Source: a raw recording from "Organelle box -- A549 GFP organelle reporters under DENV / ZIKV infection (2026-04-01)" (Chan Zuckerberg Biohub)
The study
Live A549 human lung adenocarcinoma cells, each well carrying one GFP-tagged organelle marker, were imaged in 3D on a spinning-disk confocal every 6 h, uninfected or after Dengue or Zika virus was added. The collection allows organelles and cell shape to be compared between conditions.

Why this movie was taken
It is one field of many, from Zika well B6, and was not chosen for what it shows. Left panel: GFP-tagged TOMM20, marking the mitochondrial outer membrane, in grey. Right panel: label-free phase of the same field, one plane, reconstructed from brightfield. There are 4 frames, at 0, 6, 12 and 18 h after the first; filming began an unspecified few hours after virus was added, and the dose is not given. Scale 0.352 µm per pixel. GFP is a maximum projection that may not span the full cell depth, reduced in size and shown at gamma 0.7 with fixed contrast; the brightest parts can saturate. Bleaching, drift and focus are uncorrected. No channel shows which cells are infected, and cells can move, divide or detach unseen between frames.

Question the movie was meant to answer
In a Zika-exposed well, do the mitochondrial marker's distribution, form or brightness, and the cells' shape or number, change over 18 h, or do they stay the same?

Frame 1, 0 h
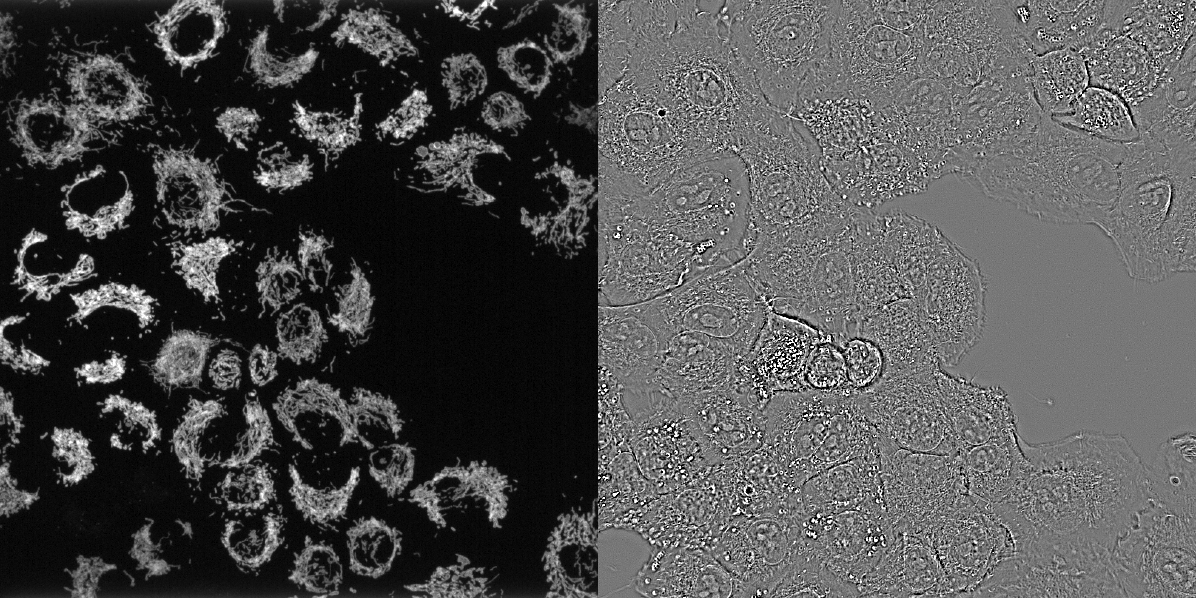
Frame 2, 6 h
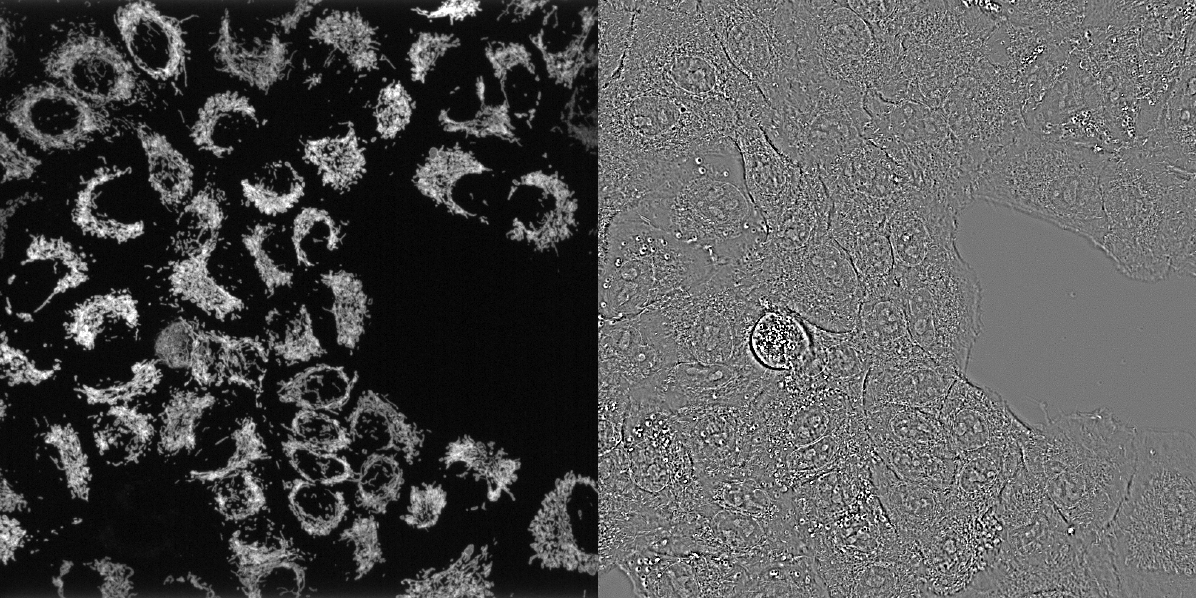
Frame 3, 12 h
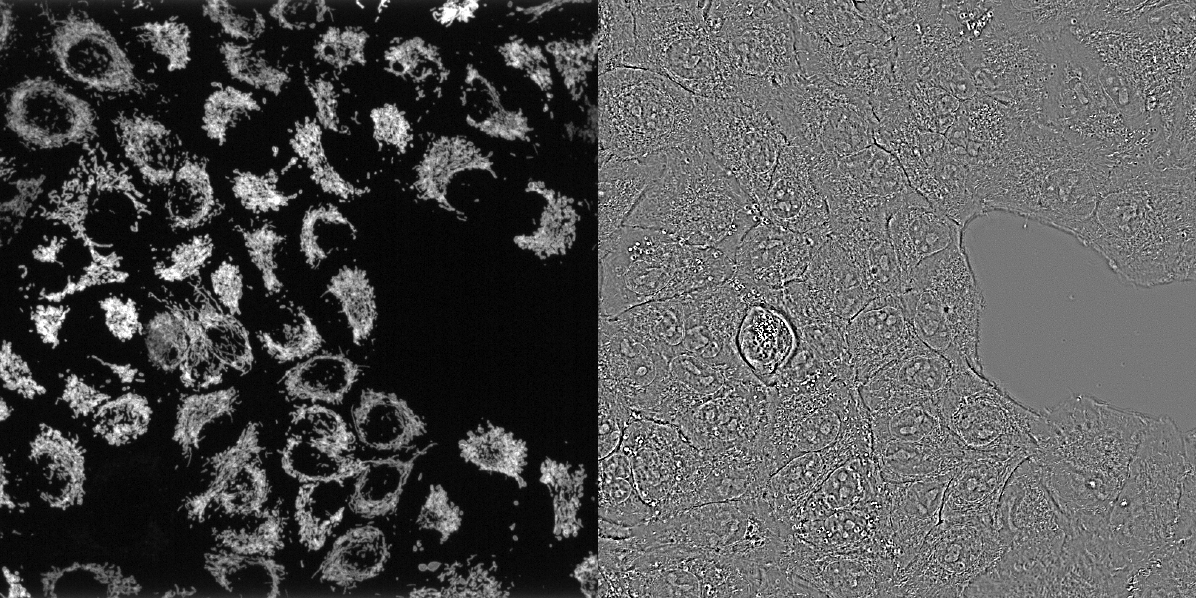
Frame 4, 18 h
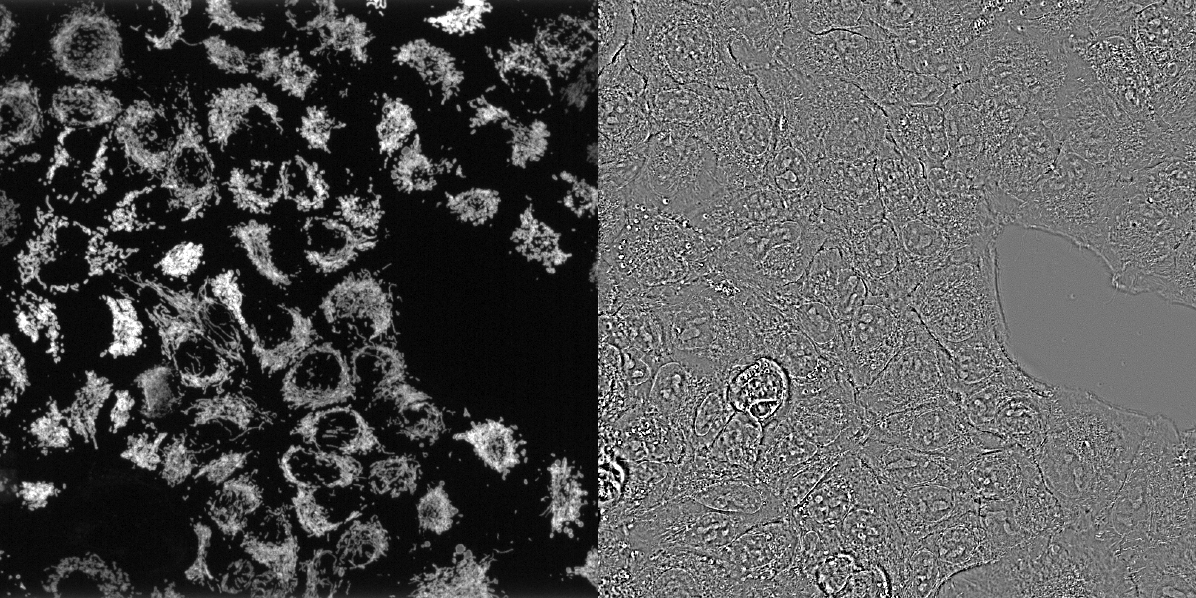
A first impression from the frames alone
A local patch of cells develops coarse, curled, beaded mitochondria around unusually large TOMM20-free bays. At 12 h one cell spreads thick, curled, partly ring-like mitochondria around a wide empty bay. By 18 h this cell and several neighbours carry separated thick rods and beads around their bays, while cells a few diameters away keep fine threads. The notes place a granular body, not a smooth nucleus, in one or two of these bays. Zika is known to replicate in juxtanuclear ER, so a spreading local infection focus is possible. Crowding, shared ancestry, pre-division fragmentation or osmotic or calcium stress would also fit. The size of the bays and the contiguity of the patch are what set it apart from the field-wide rise in small pieces, which the control also shows.

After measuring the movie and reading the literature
Mitochondria break up around a grainy perinuclear body
In one Zika-exposed field, two neighbouring cells gain a grainy area in the place or at the side of the nucleus while their mitochondria become coarse and separated, which resembles the known Zika replication compartment but is not shown to be one.

The tests this claim most needs, labels for virus, ER and DNA in 3D, cannot be run here; those that could be run gave no support for an exceptional patch.

What is seen concerns two cells. At 0 and 6 h two flat cells at the upper left carry C-shaped mitochondria around ordinary nuclei. At 12 h the upper cell's bay is filled with uniform grains, no nuclear rim is visible, and thick, curled mitochondria spread around it. The lower cell has a nucleus and, beside it, a separate granular body, both free of mitochondria. At 18 h three or four cell profiles in the patch carry separated rods and beads, and one two-lobed bay is granular throughout.

Measurements against the first reader: the 12-18 h bays have radii of 4.3-6.5 um, within the uninfected field (maxima 6.8-6.9 um), and the largest patch bays preceded the change. Looseness is clustered at least as strongly in the uninfected field (0.49 against 0.31). Fine phase texture is not exceptional. Mitochondrial width rises in the control too; only one patch clump exceeds all control clumps. Both scores are weak, since clumps are not clean cells and texture confuses grains with nucleoli.

Other fields: the combination repeats in 0 of 4. A further montage shows granular, poorly rimmed bays in about 4 of 24 ZIKV1_7 tiles and about 2 of 32 control tiles, so granularity alone is not specific. A body beside a clear nucleus was not clearly found elsewhere. Another field of the same well has fragmented mitochondria among dark vacuoles around an intact nucleus, a different state.

Could the imaging make it? Partly. A maximum projection that may miss part of the cell can make a bay look empty, and a single phase plane cutting above or below the nucleus can replace rim and nucleoli by grain. Four frames 6 h apart leave identity inferred. Separated rods and beads are harder to get this way, though a truncated projection could break up a network.

Infection with a perinuclear ER compartment is slightly preferred (about 40%) to stress fragmentation with poor nuclear focus (about 38%), chiefly because of one cell at one time. Zika's perinuclear ER compartment has been filmed (PMC10754076) and described in fixed cells (PMC13517270); its mitochondrial fragmentation is published (PMC7785723, PMC10539660). A spreading focus is untested. The record has no paper. What might remain new is only the label-free coincidence of both changes in living A549 cells, from two cells.

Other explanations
(1) Mitochondrial fragmentation from flattening, crowding or stress, with granular cytoplasm or an off-focus nuclear surface seen in the bay: ~38%. For: single coarse cells and granular bays in the control; mean width reaches 1.18 um at 18 h in the control as here; focus differs between fields. Against: the body beside a visible nucleus at 12 h.
(2) Prophase nuclei with mitochondrial fission: ~12%. For: nucleolus-free granular nucleus of ordinary size, as at control f4 y150 x309. Against: separate nucleus in the lower cell; no rounded patch cell at 18 h.
(3) Overlapping cell or second nucleus in the bay: ~7%. For: crowding, touching profiles. Against: no second cell edge seen over the bay.
(4) Early paraptosis-like vacuolation: ~3%. For: vacuolated cells in the same well. Against: no large dark vacuoles in the patch.

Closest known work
PMC10754076 (nearest; opened, selected passages): live super-resolution imaging of Zika ER clusters that grow, merge and converge into perinuclear main replication compartments. Same: a perinuclear body forming in living cells. Differs: ER and viral labels; the passages returned say nothing of how mitochondria change.
PMC13517270 (opened, passages): the Zika replication compartment is a large toroidal ER body by the nucleus; NS3 alone makes a similar one. Differs: fixed SNB-19/HEK293T cells.
PMC7785723 (opened, passages): Zika at 24 h gives short rods and swollen puncta of mitochondria in neural stem cells and SNB-19. Same mitochondrial form; other cells, infection labelled.
PMC10539660 (opened, passages): round, short mitochondria from 4 h in Zika-infected JEG-3 cells; cites elongation in another cell type. Fixed cells.
PMC11166935 (not opened, listing): label-free organelle changes with SARS-CoV-2.
Left as new, if real: the two changes seen together in living A549 cells without a viral label.

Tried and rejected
Bay radius (not larger than control). Band-passed phase texture (cannot separate a visible granular body from nuclei with nucleoli). Neighbour correlation of width and gap darkness (control equally clustered; clumps split and merge cells, and visibly fragmented ZIKV2_3 cells score only moderately, so the null is weak). ZIKV2_3 as a repeat (rejected: vacuoles round an intact nucleus). ZIKV1_7 granular bays as a repeat (rejected: no nucleus visible beside them in the tiles and the phase plane looks different).

